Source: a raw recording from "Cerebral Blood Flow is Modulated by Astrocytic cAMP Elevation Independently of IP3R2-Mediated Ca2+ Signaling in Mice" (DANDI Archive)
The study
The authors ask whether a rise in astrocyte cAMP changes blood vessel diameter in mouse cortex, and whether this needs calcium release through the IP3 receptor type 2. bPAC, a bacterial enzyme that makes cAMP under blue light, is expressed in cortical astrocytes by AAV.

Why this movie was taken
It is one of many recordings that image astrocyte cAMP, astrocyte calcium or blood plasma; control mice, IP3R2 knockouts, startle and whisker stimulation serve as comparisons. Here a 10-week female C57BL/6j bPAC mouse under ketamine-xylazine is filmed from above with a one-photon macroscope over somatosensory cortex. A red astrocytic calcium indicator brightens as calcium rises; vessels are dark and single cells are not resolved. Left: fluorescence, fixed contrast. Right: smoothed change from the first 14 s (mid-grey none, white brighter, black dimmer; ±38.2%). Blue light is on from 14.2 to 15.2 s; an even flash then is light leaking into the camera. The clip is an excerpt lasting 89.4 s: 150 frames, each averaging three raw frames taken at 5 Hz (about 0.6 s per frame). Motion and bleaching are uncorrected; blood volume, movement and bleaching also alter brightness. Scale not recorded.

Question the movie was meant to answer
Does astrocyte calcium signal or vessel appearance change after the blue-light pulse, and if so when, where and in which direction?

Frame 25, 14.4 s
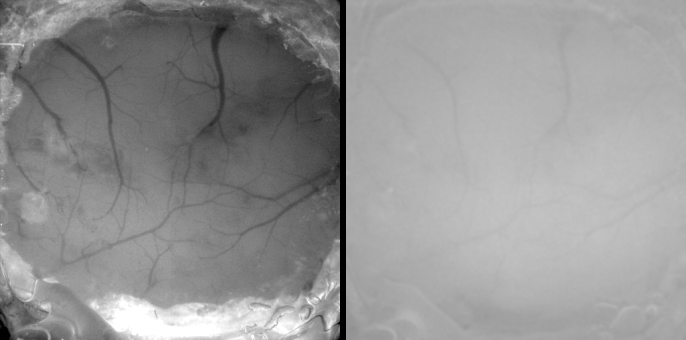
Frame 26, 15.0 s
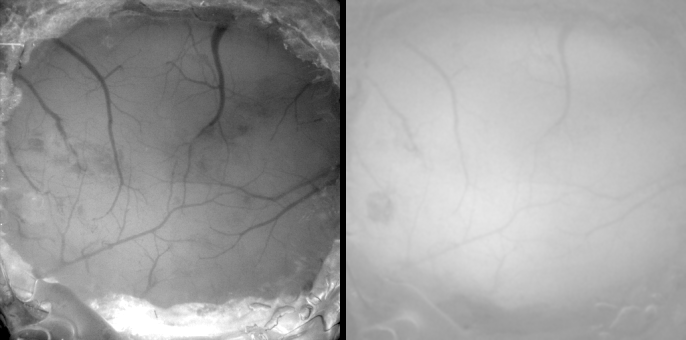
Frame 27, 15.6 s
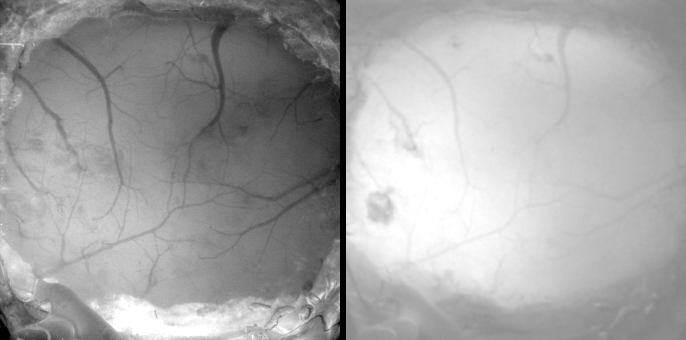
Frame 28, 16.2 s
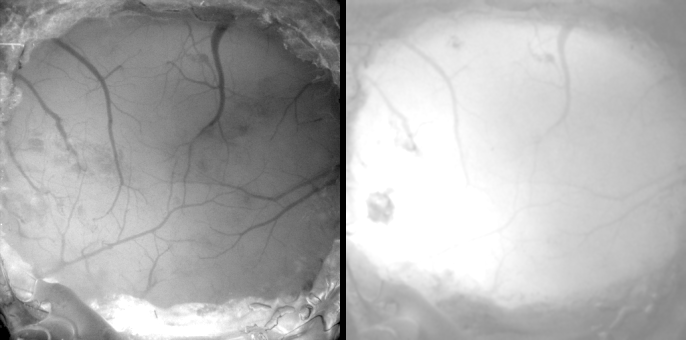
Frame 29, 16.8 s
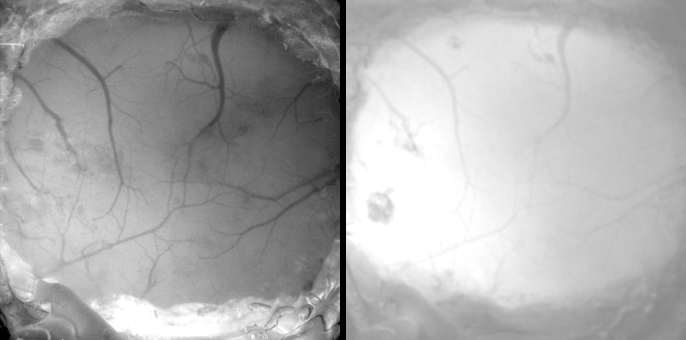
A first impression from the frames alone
Very fast, cortex-wide astrocyte calcium-indicator rise that keeps growing in the dark and turns within about 2 s. Frames: signal outgrows the leak by 15.0 s, climbs through two frames after light-off to about 43% beside the patch at 16.2 s, and is falling by 16.8 s. There is no moving front. Established: astrocyte calcium driven by Gq receptors or by cAMP effectors usually builds over seconds. Inference: such a short delay from light to near-peak suggests close coupling of cAMP to calcium (entry, PKA or Epac acting on release, or very fast autocrine signalling). Otherwise a light-driven process unrelated to cAMP contributes. The 0.6 s averaging mixes leak with response and hides the true onset.

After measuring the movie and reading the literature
Light-triggered cAMP raises astrocyte calcium signal within seconds
A short blue flash that switches on a cAMP-making enzyme in mouse brain astrocytes makes their calcium indicator brighten across the whole window, half-way up 0.8 to 1.9 s after light-on and still climbing after light-off in all 5 recordings (3 mice), whereas the one control mouse shows only the light leak.

Astrocytes carrying the light-driven cyclase bPAC brighten their red calcium indicator soon after a blue flash, and the first reader saw a real event. But the key control is one mouse whose indicator I could not show to be working, and no knockout, dead enzyme or drug recording was available, so cause and mechanism stay inferred.

In the main movie the cortex rises to 31.8% in frame 28 (baseline sd 0.17%) and falls in frame 29, with a 45% hot spot beside the patch. Motion and repeated frames are excluded.

Leaked blue light confuses the first frames. The control's 3 s pulse gives a flat step that ends with the light. With that template, leak explains frame 25, part of 26 and none of 27. The remaining signal is near zero in the first 0.6 s, about 12% in the next, then 28%, and peaks at 1.8-2.4 s. Half-rise is 0.8-0.9 s, depending on the leak estimate.

Could averaging or excerpting have made this? Averaging three raw frames blurs onset and mixes leak into frame 26, but cannot carry leak into frame 27 or later, provided the pulse lasted 1 s as recorded. It does limit timing: neither the true onset nor a fast front can be judged. The clip uses raw frames 255-704 of 1600, so trial history is unseen.

All 5 bPAC movies (3 mice) keep rising after light-off. In the main movie that dark growth is only 12% of the peak in a right-hand region; elsewhere it is 22-71%. Turning within 2 s is true of the main movie only; the others peak at 2.6-4.4 s.

In one mouse a 200 ms pulse gave as large and as quick a rise as a 1 s pulse, 70% of it after the first light-free frame. That suggests light acts as a trigger. Against generalising, the same mouse's main trial was half the size and somewhat faster.

Growth in the dark speaks against photoswitching, a known hazard with R-GECO1, and so does the control. Blood volume is unlikely to give 30-60% so quickly; pH effects are untested.

Close coupling of cAMP to calcium is compatible with the timing: bPAC-made cAMP can peak 1.2 s after a flash in neurons. The nearest paper I opened shows a Gs opsin raising calcium in cultured astrocytes, mostly through ATP and P2Y1; timing cannot separate this from PKA, Epac or entry. What remains beyond it is the in vivo, window-wide timing, which the unreadable source paper may already report. I score this as a new case of a known kind.

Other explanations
1. Light leak: it contaminates frames 25-26 but not frame 27 on (leak coefficient -0.07; control step flat and gone at pulse end). Under 2% as the cause.
2. Blue-light photoswitching of the red indicator: R-GECO1 roughly doubles after blue light and relaxes with 0.6-1 s constants (PMC3586699). Against: signal rises for about 2 s in the dark after a 200 ms pulse, and 3 s of light in the control leaves nothing. For: indicator identity not stated, control expression unverified. About 7%.
3. Blood volume (560 nm excitation): constriction would brighten tissue. Against: 30-60% within 1.8-4.4 s; in two bPAC movies vessel contrast moves only from 0.883 to 0.842 and 0.887 to 0.853, which brighter tissue around dark vessels would also give. Vessel width was not measured, so a small part is possible. About 4%.
4. Arousal or retinal response: the control had three times longer light and no rise; ketamine-xylazine. About 3%.
5. cAMP-dependent pH or another non-calcium effect on the indicator: not tested. About 12%.
6. Autocrine ATP/P2Y1 with PLC, not direct coupling: in cultured astrocytes a Gs opsin raised calcium mostly this way (PMC4169180). A version of the best explanation, fully open; level with direct coupling.

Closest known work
Nearest opened: PMC4169180 (passages). Gs opsin optoβ2AR in cultured astrocytes raises calcium; blocked by adenylate cyclase and PLC inhibitors, largely by apyrase or a P2Y1 blocker. Same: light, cAMP pathway, astrocyte calcium. Left as new relative to it: a cyclase not a receptor, in vivo, across the window, with timing. The source paper may already hold this.
- PMC8019746 (passages): Gq opsin in cortex, 1 s light, calcium onset 5.7 s (weak) or 2.8 s (strong), then 4.9 s to peak (strong). Slower, but single-cell threshold and other anaesthesia, so not directly comparable.
- PMC8522238 (passages): bPAC cAMP currents in neurons peak at 1.2 s; no astrocytes or calcium signal in the passages.
- PMC12554215 (passages): DdPAC in cortical astrocytes, potentiation without IP3R2, blood-flow increase; no calcium kinetics in the passages.
- PMC10487464 (passages): Gq opsin astrocyte calcium and vessels.
- PMC3586699 (passages): photoswitching artefact.
- PMC6981284 (abstract only): natural noradrenaline calcium and cAMP in astrocytes.
- PMC12260423: source, could not be opened.

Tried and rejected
Right panel: clips beside the patch (up to 47% of that ROI), so the left was used. Bone as leak reference: clipped, and brightens too. Vessel contrast in the main movie: 13 vessel pixels and no valid neighbours, not measured. Spontaneous fluctuation as a test that the control's indicator works: 0.14% against 0.16-0.58% in bPAC movies, mostly global, so inconclusive and not reassuring. Amplitude maps across the mouse's movies r = 0.96 and 0.56, but 23-37% of cortex is clipped in the two brighter ones; not interpreted. Leak regression fits poorly in some frames (R2 -0.56 for rec_16129993 frame 25, 0.64 for rec_16130050 frame 26) and leaves leak coefficients of 0.21 in frame 27 of rec_16130050 and rec_16130117, where I expected none, because control and bPAC leak maps differ and response is still evolving. Two movies start the pulse part of a raw frame early (frame 24 up 1.7-1.8%); allowing for this moves half-rise from 1.09 to 1.14 s and 1.83 to 1.92 s (regions also differ). A claim that pulse length does not matter was narrowed after the main trial disagreed. Searches 9, 12, 16, 17, 26 found no open paper on bPAC-evoked astrocyte calcium timing.

